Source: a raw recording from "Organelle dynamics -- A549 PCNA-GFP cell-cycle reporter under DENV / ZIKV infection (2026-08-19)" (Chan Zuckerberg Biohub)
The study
The archive filmed live A549 human lung adenocarcinoma cells, endogenously tagged with PCNA-GFP, uninfected or infected with Dengue or Zika virus at MOI 5 (70,000 cells seeded per well), in 3D on the mantis label-free and light-sheet microscope. The collection has 25 fields per condition, one well each, and was not selected for any event.

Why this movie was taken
It is one field of the uninfected control, for comparison with the infected wells. Left panel: fluorescence, white = PCNA, a reporter of DNA replication foci in S phase. Right panel: label-free phase of the same field, one plane. No channel reports infection; virtual stains are not shown. 67 frames, 30 min apart, from 5 h to 38 h after the other wells were infected; 0.227 µm per pixel. Fluorescence is a projection that may not span the whole cell depth, reduced in size, at gamma 0.55 and fixed contrast; the brightest parts can saturate. Bleaching, drift and focus were not corrected. Fields of one well can overlap, so they are not independent replicates.

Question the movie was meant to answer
How do the PCNA signal and the shape, number and behaviour of uninfected cells change, if at all, over these 33 h?

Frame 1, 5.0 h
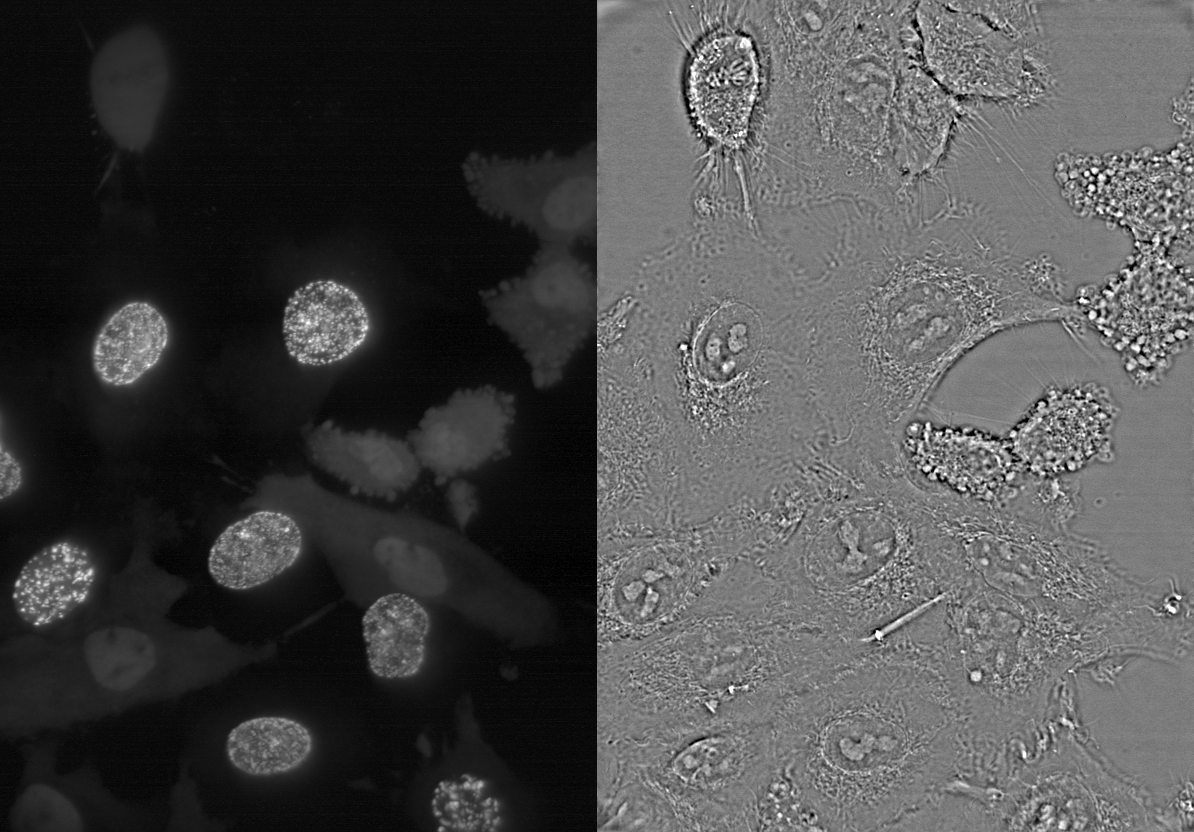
PCNA is a ring-shaped clamp that encircles DNA and holds polymerases at the replication fork, so in these A549 cells the tagged protein reports the cell cycle. In other PCNA-reporter cells, it is diffuse in the nucleus in G1 and G2, gathers into foci where forks cluster in S phase, and spreads through the cell once the nuclear envelope breaks down at mitosis. Without virus, this field sets the baseline for cycling, division and death over 33 h.

The population is now asynchronous, with much of it replicating. Eight nuclei, two cut by the field's edge, carry PCNA foci. Several are filled with fine, dense foci, which suggests early to mid S phase; two lower ones have fewer, coarser foci, probably later S, when heterochromatin is copied. Other cells are dim, with faint, smooth nuclei and signal in the cytoplasm too. They could be outside S phase, express little tagged PCNA, or be partly autofluorescent.

Most cells are spread flat, with clear nucleoli and granular organelles around the nucleus. The compact upper cell, tethered by retraction fibres, has even signal throughout and bar-like internal structures, so it may be in mitosis. The knobbly, dim cells beside the open gap look blebbed; whether they are stressed, dying or respreading needs later frames.

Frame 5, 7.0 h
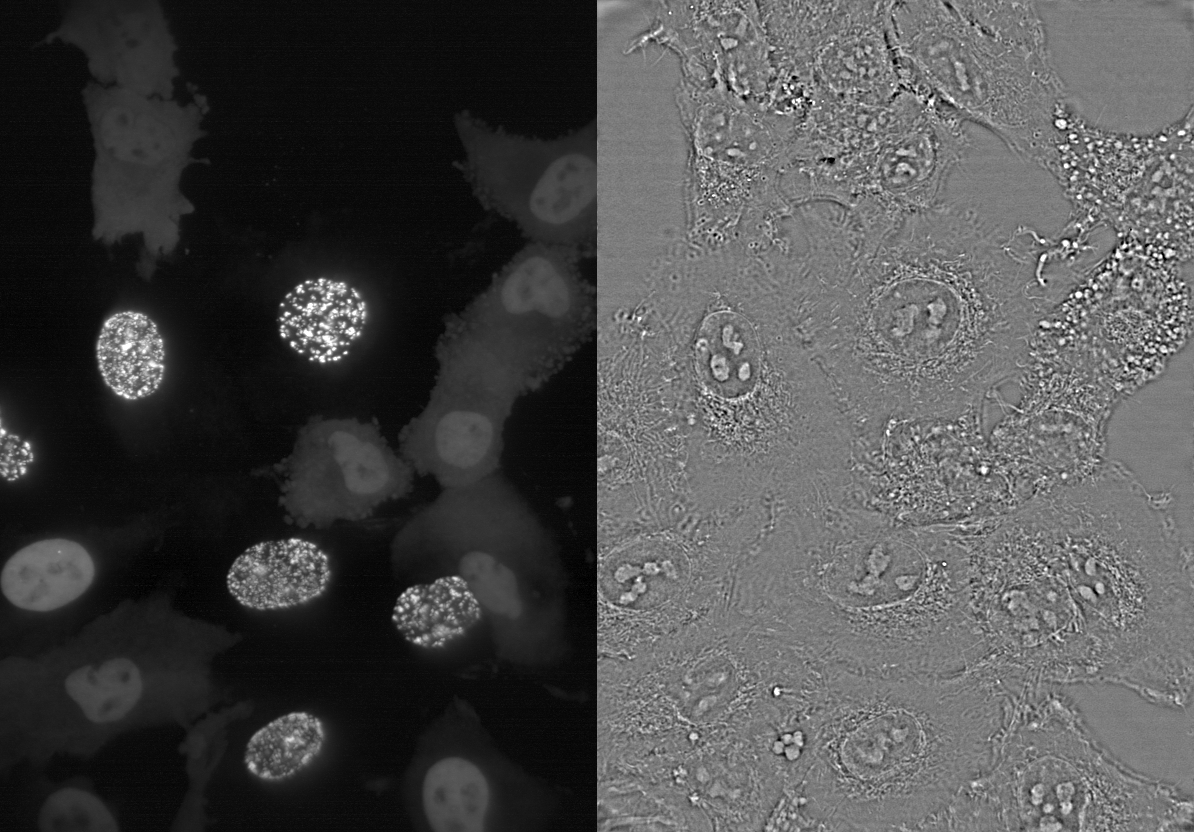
Replication programmes advance over these two hours, and two cells finish S phase. The two lower nuclei with coarse foci lose them, one by about 6.0 h and the other by about 6.5 h after passing through a few large dots. Both end smooth with dark nucleoli, which fits PCNA unloading from the last forks as the cells enter G2. In the round upper nucleus, fine foci give way to fewer, brighter, larger ones, suggesting progress to mid or late S; other nuclei coarsen more modestly.

The compact upper cell was in mitosis: two daughters are apart by 5.5 h and spread flat by 7.0 h. Its neighbour rounds up around a plate-like bar at 6.0 h and soon flattens, so it probably divided too. It shows no detectable PCNA, so some dark cells are cycling with little or no tagged protein.

The knobbly cells spread, close the gap and gain clearer nuclear PCNA. That argues against death and suggests recovery, perhaps early G1 after division.

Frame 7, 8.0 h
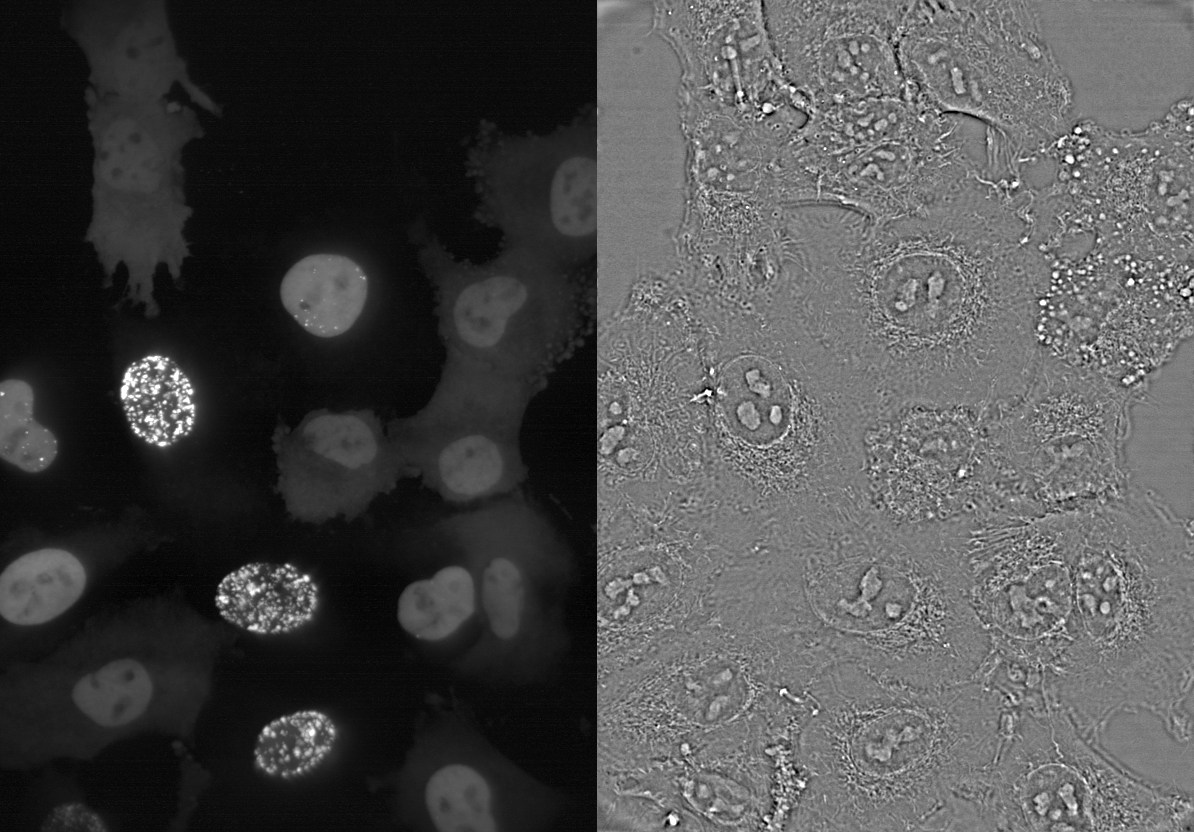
Three more nuclei reach the end of S phase and appear to enter G2. In the round upper cell and the one beside the dim nucleus at lower right, PCNA foci thin out by 7.5 h while the nucleoplasm between them brightens. By 8.0 h both are nearly smooth, as is the nucleus at the left edge, which was still full of foci half an hour earlier. This fits clamps coming off finished DNA and rejoining the soluble nuclear pool: in the round nucleus the signal between foci rises by about a quarter in the last half hour. Its summed signal falls by about a third, but a projection with saturated foci cannot tell loss of protein from its spreading out. The round nucleus keeps small dots near its rim and a nucleolus, where late-replicating heterochromatin often lies, so a few forks probably remain active. All three keep intact nuclei with nucleoli, so this is not mitosis.

The upper-left, central and lower nuclei keep replicating, and their foci grow coarser, most clearly in the upper-left one. A dim nucleus at the lower edge gains fine speckles, possibly starting S phase.

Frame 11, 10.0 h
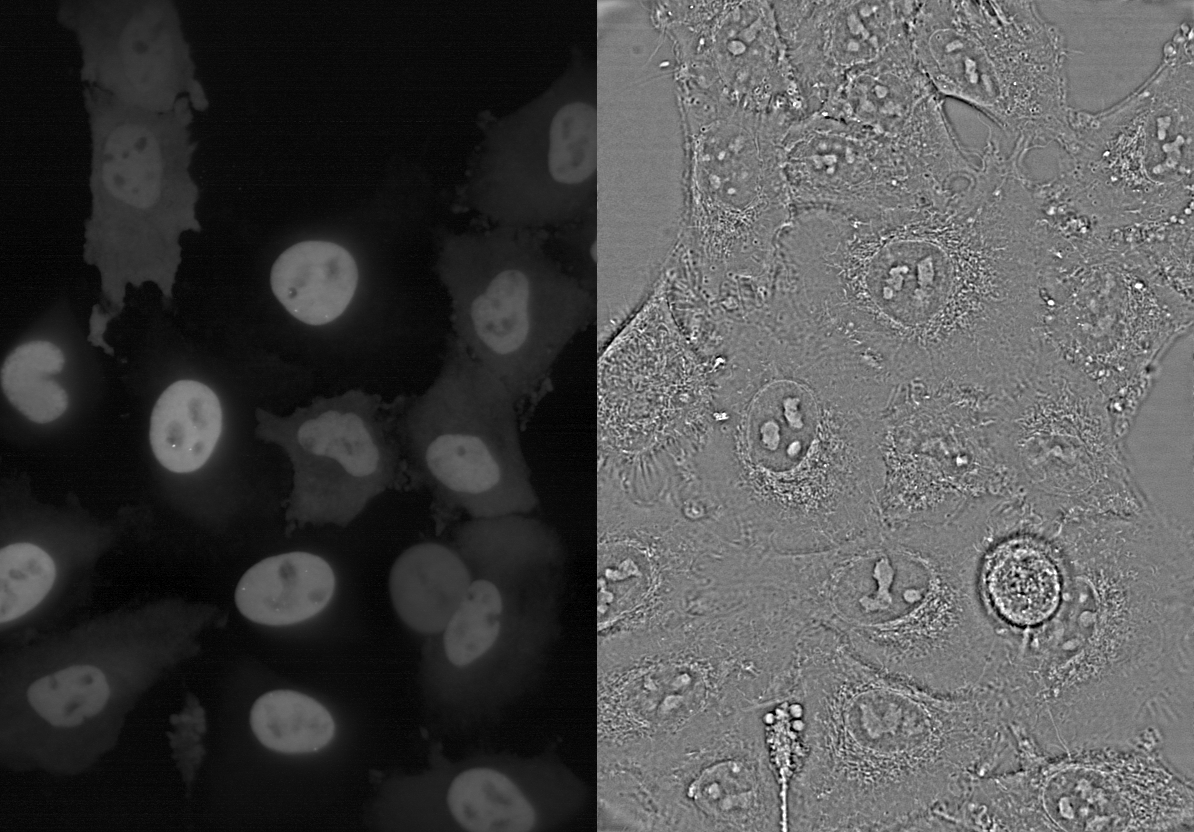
The last three replicating nuclei finish most of S phase, and the first cell moves from G2 into mitosis. PCNA foci collapse to small dots by 8.5 h in the lower nucleus and by 9.0 h in the upper-left and central ones. As before, the nucleoplasm brightens as foci vanish. A few dots linger at rims and beside nucleoli, so the last forks, or their clamps, clear more slowly.

The lower-right cell whose foci had faded by 8.0 h retracts around a blocky nucleus at 9.5 h. By 10.0 h it is a sphere with dim, even PCNA throughout: its nuclear envelope has broken down, diluting nuclear PCNA into the cytoplasm. This supports the G2 reading and puts its G2 at only about 2 h. The left-edge cell may follow: its edge is retracting and nucleoli have faded, but PCNA remains in an indented nucleus, as expected in prophase.

The speckled lower-edge nucleus is no longer visible, so its S-phase entry remains unconfirmed.

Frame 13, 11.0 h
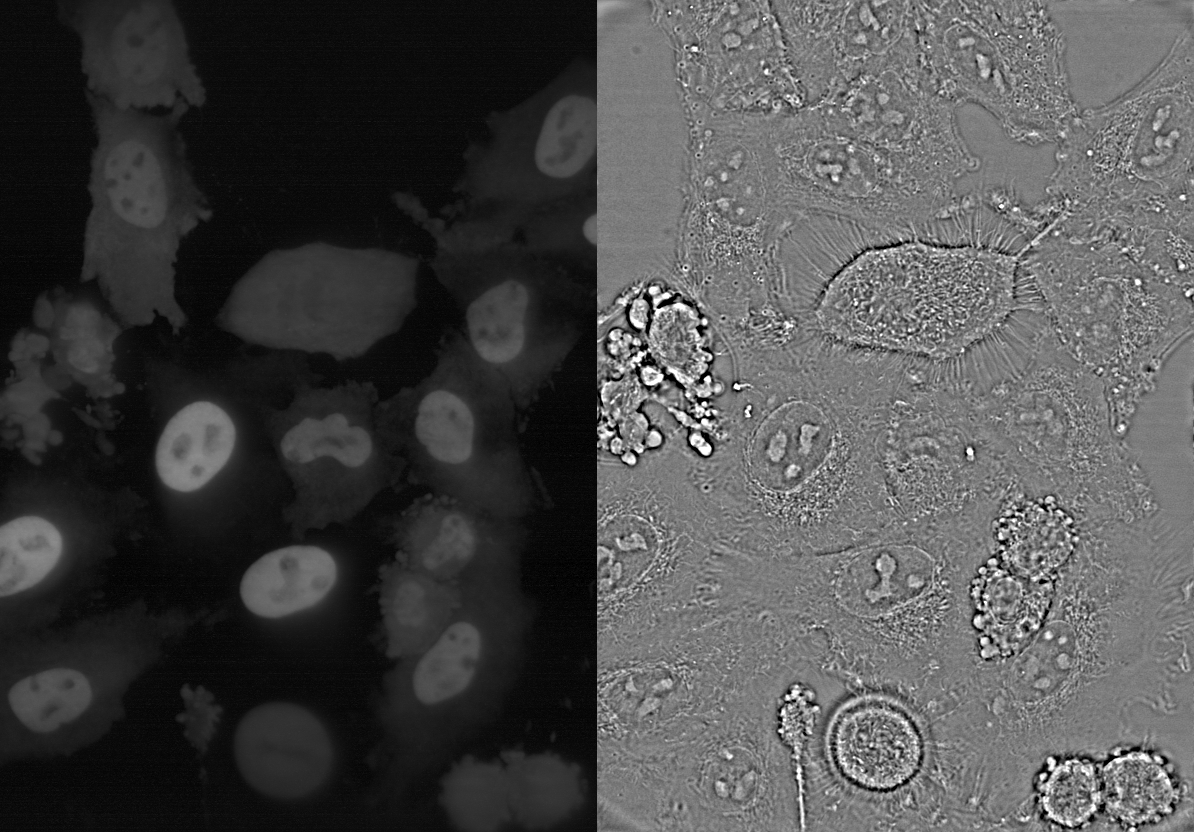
A wave of mitosis now follows the earlier wave of S-phase exits: three cells divide and two more enter mitosis. The lower-right sphere splits by 10.5 h. The left-edge cell, whose prophase reading now holds, spreads its PCNA through the cytoplasm by 10.5 h and appears as two knobbly masses by 11.0 h. The lower-right-edge cell, the first to finish S phase near 6.0 h, goes from an intact nucleus to two daughters within the hour, after about 4.5 h in G2.

PCNA is already regathering in some daughter nuclei, as expected when envelopes reform and import resumes. Their blebs probably reflect a contractile cortex during mitotic exit rather than death, which strengthens the early-G1 reading of the first knobbly cells.

The lower cell is now a sphere with a dark bar across its PCNA, a metaphase plate whose condensed chromosomes exclude the soluble clamp. The round-nucleus upper cell loses its nucleus between 10.5 and 11.0 h and retracts on fibres. Both spent roughly 2–3 h in G2, so G2 length varies at least twofold. The central and upper-left nuclei remain in G2, as does the lower-left one, which left S phase by 6.5 h.

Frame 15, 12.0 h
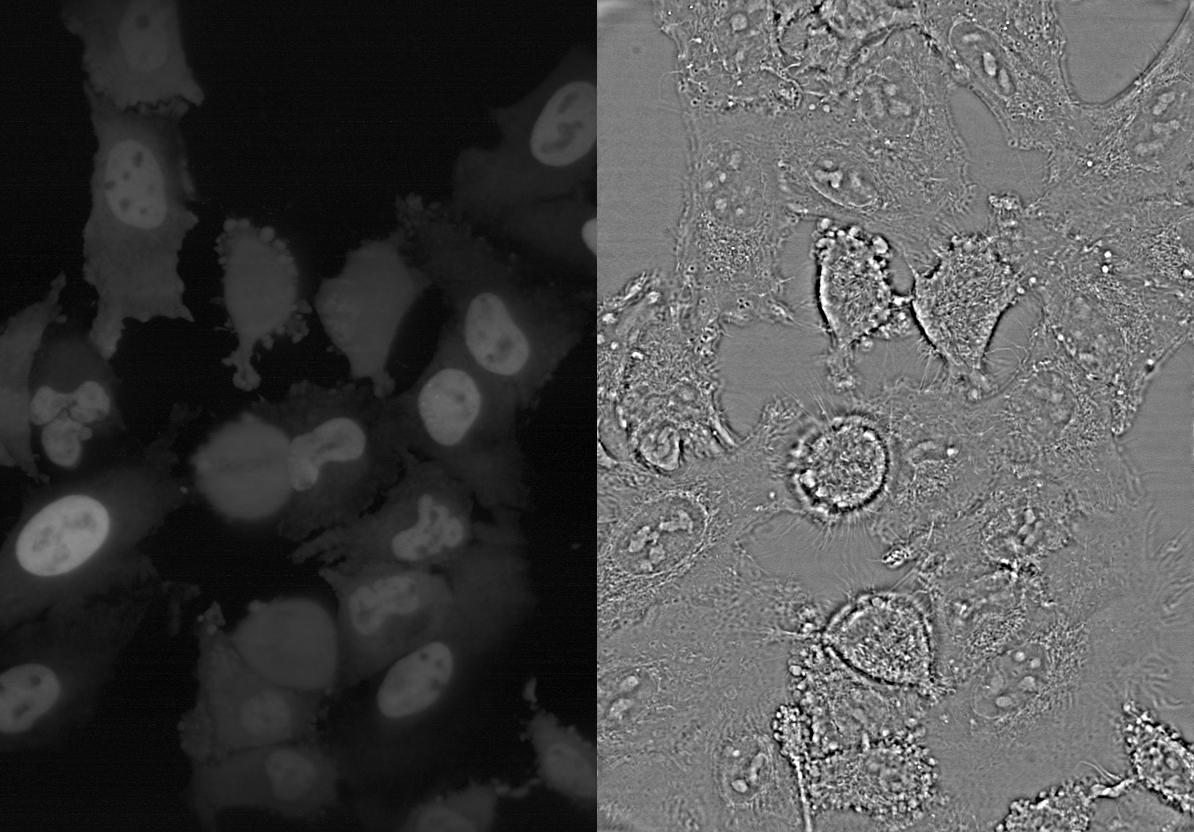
The mitotic wave continues: two cells complete division and two more of the bright G2 cells enter mitosis. The round-nucleus upper cell becomes a sphere with a metaphase plate at 11.5 h, and by 12.0 h is two daughters joined by a thin bridge, probably the midbody. The lower sphere splits by 11.5 h; its daughters flatten and start regathering PCNA.

The two bright nuclei mid-field are intact at 11.5 h. By 12.0 h the upper cell is a sphere with a plate excluding PCNA, so envelope breakdown and chromosome alignment took under 30 min. The lower one is rounding with PCNA dispersed. Both had about 3 h in G2. The bright nucleus near the left edge, free of foci since 6.5 h, stays in G2 after 5.5 h, so finishing S phase early did not bring it to mitosis first.

Older daughters lose their blebs and spread, confirming exit from mitosis rather than death. Their nuclei are dimmer than G2 nuclei, as expected after PCNA is shared out and only partly reimported, and are lobed. One left-edge daughter's three lobes, with a tiny satellite body, could reflect uneven envelope reassembly or missegregation.

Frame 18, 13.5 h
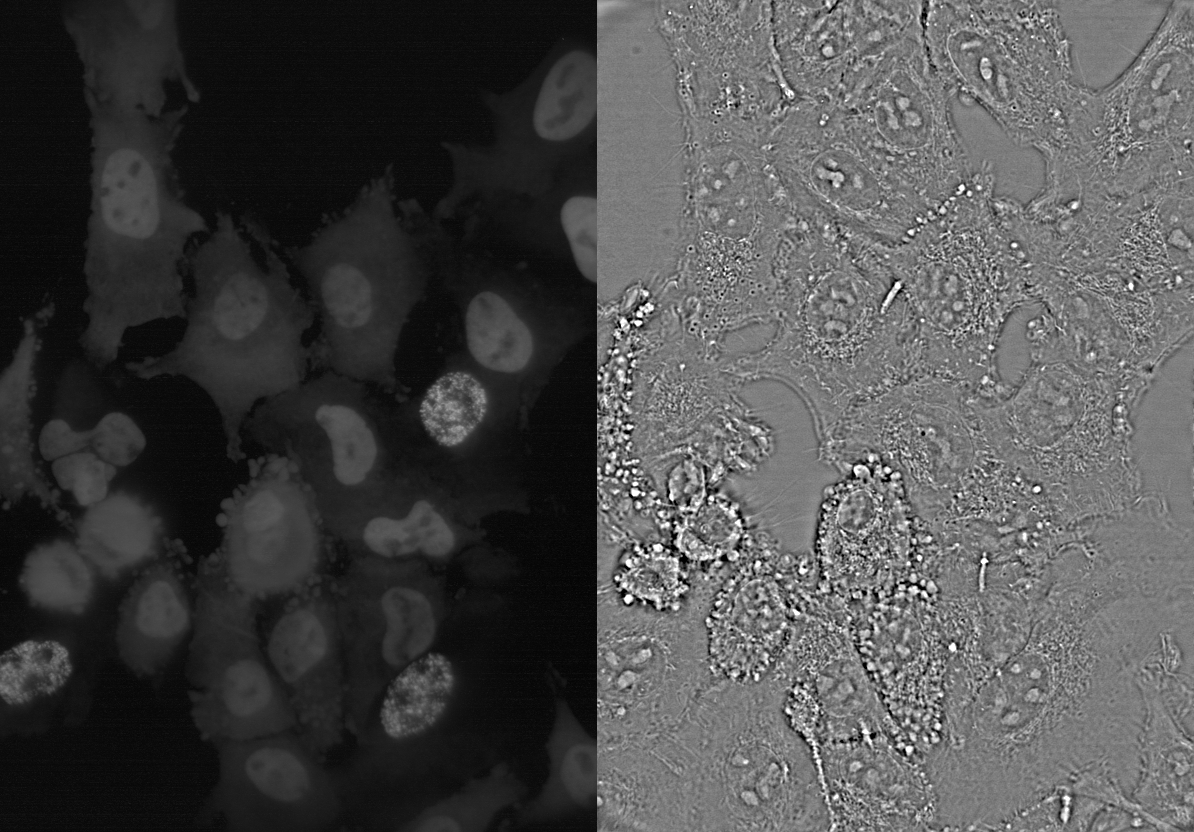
The cell cycle is now turning over at both ends: the mitotic wave finishes while three smooth nuclei (mid-right, lower right, lower left edge) enter S phase. PCNA speckles appear in two by 12.5 h, and fine foci fill all three by 13.0 h, so soluble PCNA is loaded at many forks within about an hour. All three have been smooth and dim since 5.0 h, so they had spent at least 7.5 h outside S phase. The mid-right one was one of the first knobbly cells, probably newly divided then, which makes it a G1 cell.

The left-edge G2 cell is intact at 12.5 h, a PCNA-filled sphere at 13.0 h and two blebbing daughters by 13.5 h; its G2 lasted about 6–6.5 h. The lower mid-field cell divides by 12.5 h, and both daughters regain nuclear PCNA. Its upper neighbour blebs and rebuilds nuclear signal as one large body, with what may be overlapping nuclei. Stacked daughters or failed cytokinesis could explain this.

The upper daughters spread and reimport PCNA, with a rod, probably the midbody, still between them. Some older lobed nuclei are becoming bean-shaped, but the three-lobed one persists, which makes slow envelope reshaping alone less likely.

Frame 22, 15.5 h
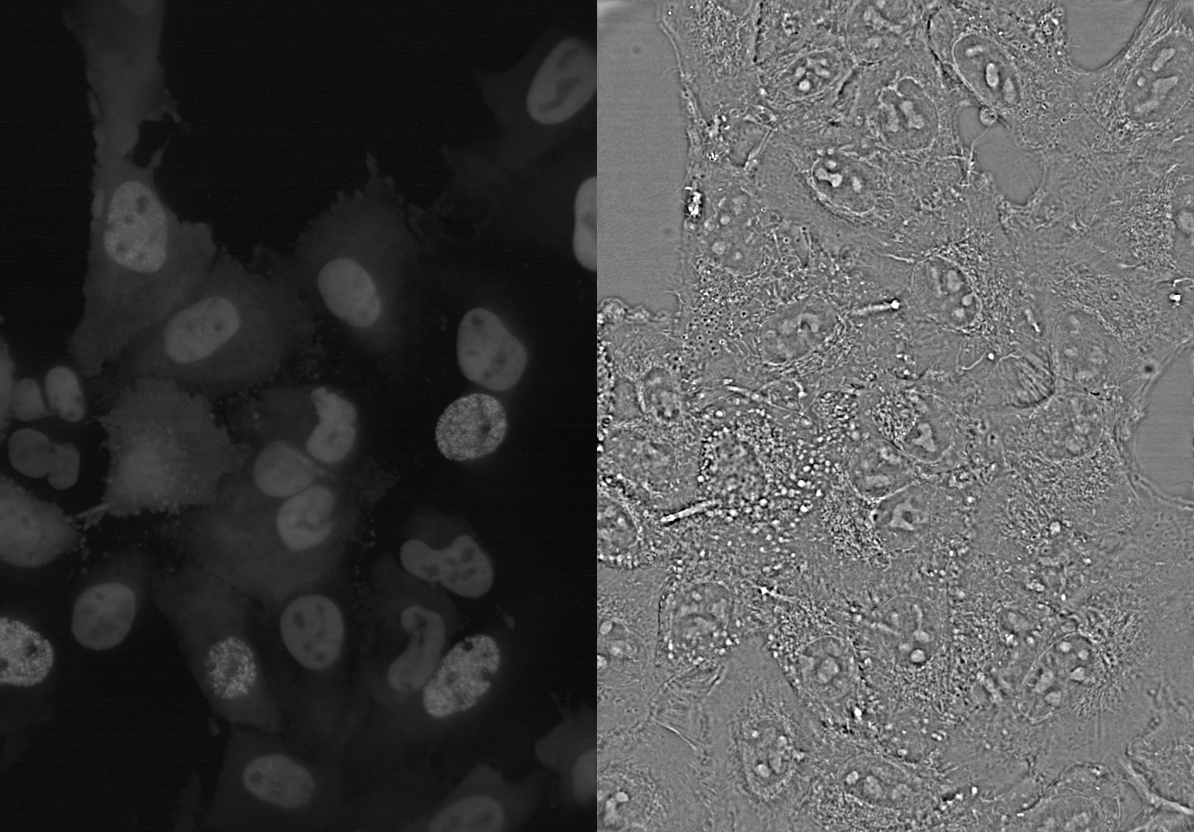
The field is now in interphase, with no new mitosis: daughters flatten and reimport PCNA, and replication restarts. A lower-middle nucleus is smooth at 14.0 h, faintly speckled at 14.5 h and full of foci by 15.0 h. It is a daughter of the lower sphere that split by 11.5 h, so its G1 lasted only about 3–3.5 h. The upper-left nucleus turns finely mottled by 15.5 h, probably entering S phase too; it belongs to a daughter of the cell that divided at 5.5 h, giving a G1 of about 10 h. G1 is thus the more variable gap. The three earlier entrants keep replicating.

The large mid-field body resolves by 14.0 h into two adjacent nuclei in what looks like one cytoplasm, and no boundary appears later. Failed cytokinesis is now likelier than stacked daughters. The three-lobed left-edge nucleus now looks like separate bodies, consistent with a segregation error, though overlapping neighbours remain possible.

One younger left-edge daughter spreads across the gap but still lacks a distinct PCNA-rich nucleus 2 h after division. Others refilled within about an hour, so its import may be delayed or its envelope faulty.

